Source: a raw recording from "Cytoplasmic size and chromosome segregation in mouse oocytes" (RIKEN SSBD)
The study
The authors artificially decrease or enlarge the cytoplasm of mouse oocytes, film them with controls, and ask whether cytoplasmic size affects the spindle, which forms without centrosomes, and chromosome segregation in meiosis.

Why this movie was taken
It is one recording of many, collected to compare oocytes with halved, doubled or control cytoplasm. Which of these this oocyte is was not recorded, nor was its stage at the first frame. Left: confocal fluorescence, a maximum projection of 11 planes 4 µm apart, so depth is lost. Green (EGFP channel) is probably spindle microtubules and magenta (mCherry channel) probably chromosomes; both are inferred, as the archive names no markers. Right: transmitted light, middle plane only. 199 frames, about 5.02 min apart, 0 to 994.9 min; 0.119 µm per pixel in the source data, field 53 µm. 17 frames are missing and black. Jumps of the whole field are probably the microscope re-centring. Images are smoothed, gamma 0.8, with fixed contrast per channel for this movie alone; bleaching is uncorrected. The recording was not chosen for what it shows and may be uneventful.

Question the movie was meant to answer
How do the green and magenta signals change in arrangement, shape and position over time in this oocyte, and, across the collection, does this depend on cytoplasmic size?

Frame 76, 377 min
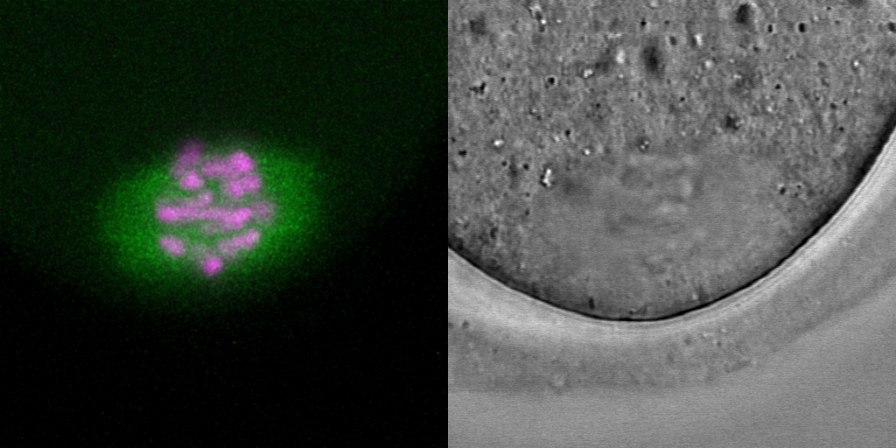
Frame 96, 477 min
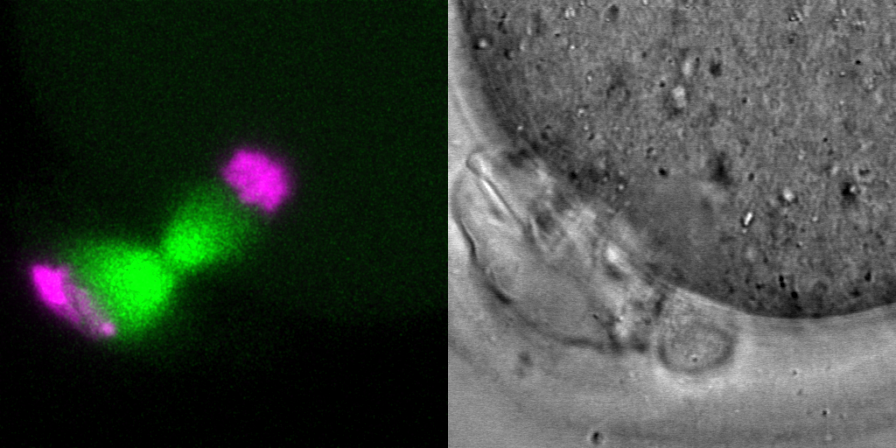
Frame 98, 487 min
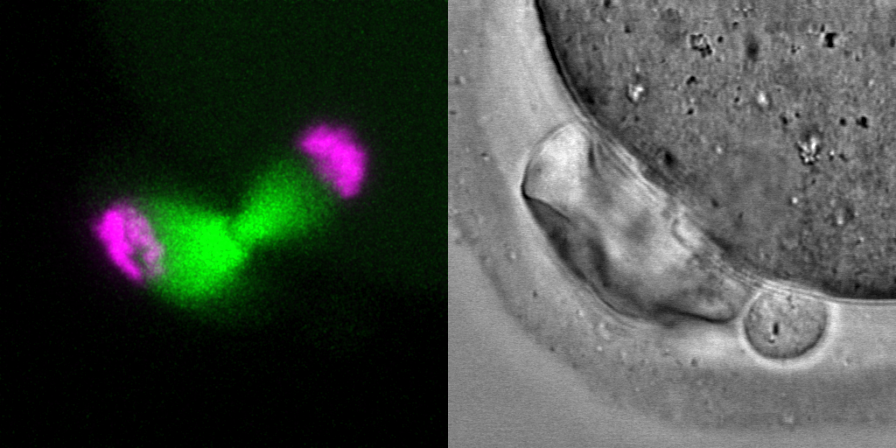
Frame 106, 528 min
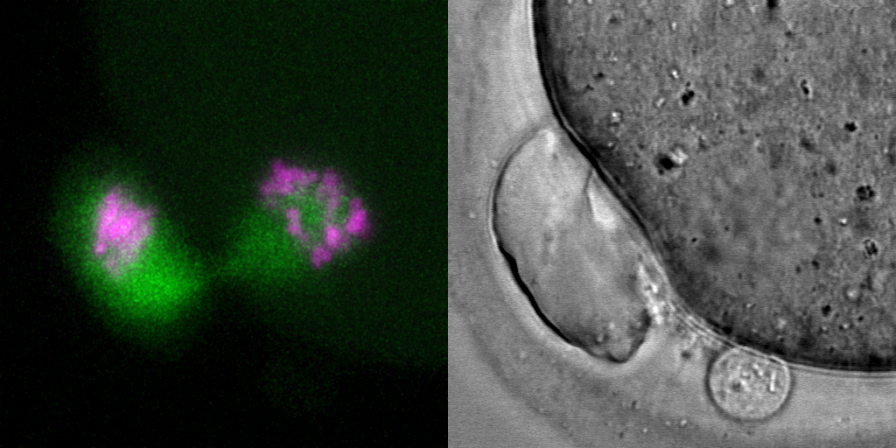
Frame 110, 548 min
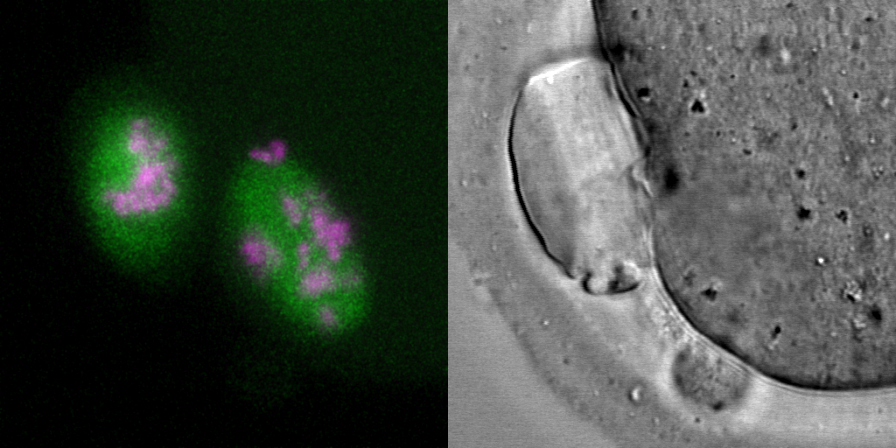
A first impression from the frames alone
Anaphase I starts on a spindle parallel to the cortex, the cortex bulges near both chromosome sets, and the spindle then turns so that one bulge becomes the polar body. Seen: the spindle is still parallel to a smooth cortex at 422 min. By 452 min two bulges flank a notch and the spindle is oblique. By 477 min one chromosome set lies in the polar body, and a round chromatin-free body sits beside it. Established: mouse meiosis I spindles are usually described as migrating pole-first to the cortex before anaphase, whereas parallel spindles that rotate after anaphase onset are typical of activated metaphase II eggs. Inference: the nucleus began fairly close to one edge, so a short migration path may have left the spindle lying parallel. Chromatin signals from both sets could then have induced two competing protrusions, with rotation breaking the symmetry.

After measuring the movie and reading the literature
Egg's first division: two bulges, then a turn
In this mouse egg's first meiotic division, the chromosomes began to separate along the cell surface rather than towards it, the surface swelled into two bulges with a notch between them, and the division apparatus turned so that one set of chromosomes left in the larger bulge; paired bulges were seen in all four eggs examined, but a clearly measured parallel start in only two.

Three things could not be tested and limit what follows: depth, because the planes are merged; mechanism, because no actin, myosin or RhoA marker was imaged; and contrast, because no movie with a perpendicular onset was available.

A mouse oocyte's first division discards half its chromosomes in a small polar body. The meiosis I spindle is usually described as reaching the cortex pole first; in meiosis II it lies parallel and turns after anaphase begins. Did this meiosis I oocyte take the second route?

In projection, yes. The spindle axis stayed 79-90 degrees from the local radius in 58 of 58 frames before and at anaphase onset, while its centre approached the outline from about 16 to 10 um. At frame 88 the sets were separating at equal depths under a smooth cortex. Five minutes later two unequal bulges flanked a notch over the midzone and the image axis had turned by about 20 degrees. One set then entered the larger bulge, the polar body. The smaller narrowed, and a round chromatin-free body lay in its place, an identity followed only by eye.

Paired bulges were seen in 4 of 4 oocytes, scored by eye. Parallel onset is well measured in 2 of 4: L26 was oblique (67 degrees), and L17's geometry is poorly defined, with 46% of its metaphase frames below 45 degrees. L10 alone resolves the order: bulges while the axis was still 80-86 degrees, turning about 15 minutes later, though only to 38-54 degrees in projection.

Could projection produce this? Not the bulges, which are in a single transmitted plane. It could hide a tilt: projected spindle length fell from 32-35 to 25.7 um before anaphase, which fits shortening or a tilt of up to about 43 degrees. Equal set depths and two bulges argue against a large tilt but do not exclude one. Image axes later wander as cells move, so the final angle is not measured.

The best explanation is the anaphase II scheme of a one-sided furrow with cortical attraction of each set (PMC8448345). This is inferred; cytoplasm squeezed by the furrow alone remains possible. The near-edge nucleus idea, and any effect of cytoplasmic size, are untested.

The nearest paper opened, PMC6168559, already reports cortical non-perpendicular meiosis I spindles with near-side furrowing, and cites parallel ones that rotate. What is left as new is the paired-bulge stage in meiosis I, in four oocytes, and less securely the fate of the losing bulge in one. The source paper's full text was not available; its abstract does not mention this.

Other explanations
1. Projection hides a tilt and one pole already pointed to the cortex. It cannot be run down without z-planes. For: projected length fell from 32-35 to 25.7 um. Against: equal set depths at frame 88, and two bulges with a notch in the single transmitted plane. Likelihood 0.2 of a tilt large enough to change the reading.

2. The second bulge is an unrelated bleb. Against: it appears in the same interval, opposite the other across the notch, near the second set, and pairing was seen in 4 of 4. For: polar bodies here bleb actively, and another small vesicle forms at frames 94-95. Likelihood 0.1 for the bulge; higher, about 0.3, for the later round body being a polar body bleb.

3. Purely mechanical: midzone furrowing squeezes cytoplasm into two lobes. Not excluded; no marker. Likelihood 0.3 as main cause.

4. The whole oocyte turned. Against: in the main movie the sets go from equal to unequal depths and one ends in the polar body. Cell movement does contaminate the image axis. Likelihood under 0.05 as the sole cause.

5. Manipulation or flattening favours parallel spindles. Cannot be tested. Likelihood of a contribution 0.3.

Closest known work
NEAREST: PMC6168559 (passages opened). Mouse MI: most oocytes began anaphase perpendicular; cortical non-perpendicular spindles (over 10 deg off) furrowed early at the near cortex only (n = 11), and divided asymmetrically if one pole became anchored after onset (n = 13, Fig. 8f by caption). It describes two empty protrusions for MII, says whether protrusion precedes spindle ingress is unknown for MI, and cites Elbaz 2010 (not opened) for parallel MI spindles that turn 90 deg after anaphase. Same: cortical non-perpendicular MI onset, near-side furrow, asymmetric outcome. Left as new: paired bulges flanking the midzone in MI, not found in the passages read; its movies were not viewed.

PMC8448345 (passages opened). Activated MII: central furrow, two protrusions, rotation, collapse of the protrusion over the retained set. Same sequence, other division.

PMC3179692 (passages opened). MII: cap protrusion and unilateral furrow help rotate the spindle.

PMC3690527 (passages opened). Two Cdc42-GTP protrusions in activated MII; PB1 emission possible without Cdc42, which counsels against assuming the MII signalling in MI.

PMC7341875 (passages opened). MI bulges after Nampt depletion, from membrane ingression: supports rival 3.

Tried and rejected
- Circle fits after bulging (main, frame 89 on): errors 1.4-3 um, angles rejected.
- L26 fits at frames 105, 107 and 110 diverged; discarded. Only 24 of 58 L26 frames passed the filters.
- Size class from fitted radius: rejected; the main fit falls from 39.5 to 27 um as the visible arc changes.
- Two-cluster chromosome axis before anaphase follows the plate; the green axis was used.
- Green of the round body: search window not reliably placed.
- Stable projected length as an argument against tilt: withdrawn, because length fell over metaphase.
- "Near-parallel in all four movies": withdrawn; 2 of 4 are well measured.
- Bulges were not segmented or scored blind.
- Searches for MI paired bulges returned mainly the same MI and MII papers.

